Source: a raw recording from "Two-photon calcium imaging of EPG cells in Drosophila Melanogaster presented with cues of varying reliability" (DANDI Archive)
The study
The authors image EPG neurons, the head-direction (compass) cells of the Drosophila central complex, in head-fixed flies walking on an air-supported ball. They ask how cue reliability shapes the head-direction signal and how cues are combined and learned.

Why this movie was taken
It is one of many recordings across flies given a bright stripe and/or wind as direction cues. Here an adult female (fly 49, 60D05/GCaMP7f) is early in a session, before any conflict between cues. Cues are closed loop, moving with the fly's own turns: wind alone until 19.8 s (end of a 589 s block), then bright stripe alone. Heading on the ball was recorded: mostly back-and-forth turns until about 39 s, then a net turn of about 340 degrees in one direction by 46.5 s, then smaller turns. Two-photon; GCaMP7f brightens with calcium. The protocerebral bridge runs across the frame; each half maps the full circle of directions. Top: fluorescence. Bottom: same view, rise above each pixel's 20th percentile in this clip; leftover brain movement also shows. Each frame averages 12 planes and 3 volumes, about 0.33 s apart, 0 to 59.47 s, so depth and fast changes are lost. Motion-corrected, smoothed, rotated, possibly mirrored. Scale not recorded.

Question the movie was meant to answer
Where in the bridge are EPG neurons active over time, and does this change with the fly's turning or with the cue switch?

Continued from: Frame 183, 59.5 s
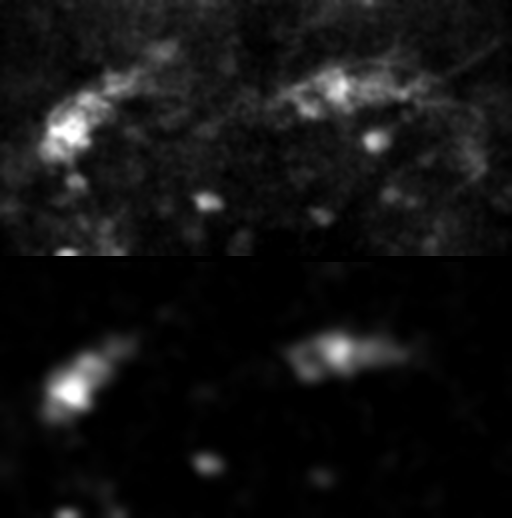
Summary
EPG neurons hold a heading estimate as a bump of activity. It appears once in each half of the bridge, because each half maps the full ring. Recurrent excitation and inhibition probably sustain it, PEN neurons probably push it during turns, and wind or stripe anchors it.

Under wind, the bumps travelled together from their starting glomeruli (0.0 s) to the first half's midline end and the other half's outermost tip by 1.3 s. They mostly rested there, with excursions onward at 5.9 and 16.3 s and back near 9.5 s. From about 20 s, as the stripe replaced the wind and the fly turned about 80 degrees, they crossed the wrap-around point and settled in the first half's outer tip and the other half's inner glomeruli. They rocked there, swinging back across the wrap-around point at 34.3 and 36.3 s. From 39.9 s they swept onward through the remaining glomeruli, crossed the wrap-around point near 44.8 s and regained their earlier sites by 47.1 s. Rocking then resumed, with brief returns at 48.0, 57.2 and 58.5 s.

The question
Largely answered for turning, partly for the cue switch. The movie shows clearly where EPG neurons are active: one bump per half, moving in matched directions (0.0, 17.0, 37.3, 59.5 s). Bump movement follows turning. Over successive 1.5 s steps, changes in bump position and recorded heading correlate at about 0.84, and at 0.81 without the lap. During the lap (39.0-46.5 s) the fly turned about 340 degrees and the bumps travelled about 350. One clear mismatch comes near 55.5 s, when the bumps stayed onward after the fly had begun turning back.

The move at about 20 s was mostly the fly's own turn. Even so, bump position minus heading shifted onward by about 50 degrees between the wind and stripe periods, building up over roughly the first six seconds, and persisted after the lap. At nearly the same heading, the first half's outer tip is weak under wind but strong at 34.3 s. This suggests that the stripe re-anchors the compass at a different offset. In other work, wind and visual ring neurons inhibit EPG cells through plastic synapses that can store such offsets (PMC12724720). One switch in one fly cannot exclude slow drift. Repeated switches back and forth in the same fly would separate the two.

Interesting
1. The outer tips look brighter than their midline ring neighbours (17.0, 36.3 s; the first half at 44.8 s). Relative to each site's own resting level, the first half's tip and midline end rise about equally, nearly fourfold, and the other half's outermost tip about fivefold. Labelling, axon density or depth therefore explains most of the difference. Moderate confidence. Test with a calcium-insensitive co-marker and equal dwell times at all headings.

2. A probable cell body below the first half's inner glomeruli brightens when the bump occupies the first half's outer arm and the other half's matching glomeruli (31.0, 40.5, 57.2 s), and lags the swings. Activity there, smoothed with a time constant of about 2 s, reproduces its signal closely. This suggests that somatic calcium integrates firing slowly. Good confidence in the lag, low in cell identity. Test by photoactivating the cell to trace its glomerulus, then imaging soma and axon together at higher speed.

3. During the lap, the other half's innermost glomeruli lit from 42.8 s, but the first half's outer tip rose clearly only from 44.1 s. On backward swings (36.3, 48.0 s) the order mirrors this: the tip dims while the innermost glomeruli stay lit. A fixed shift between the halves' maps explains both, and the known one-wedge, 22.5 degree interleaving of left and right projections (PMC9477501) predicts this order. Moderate confidence, since the midline was not marked. Test with a midline marker and many crossings at higher speed.

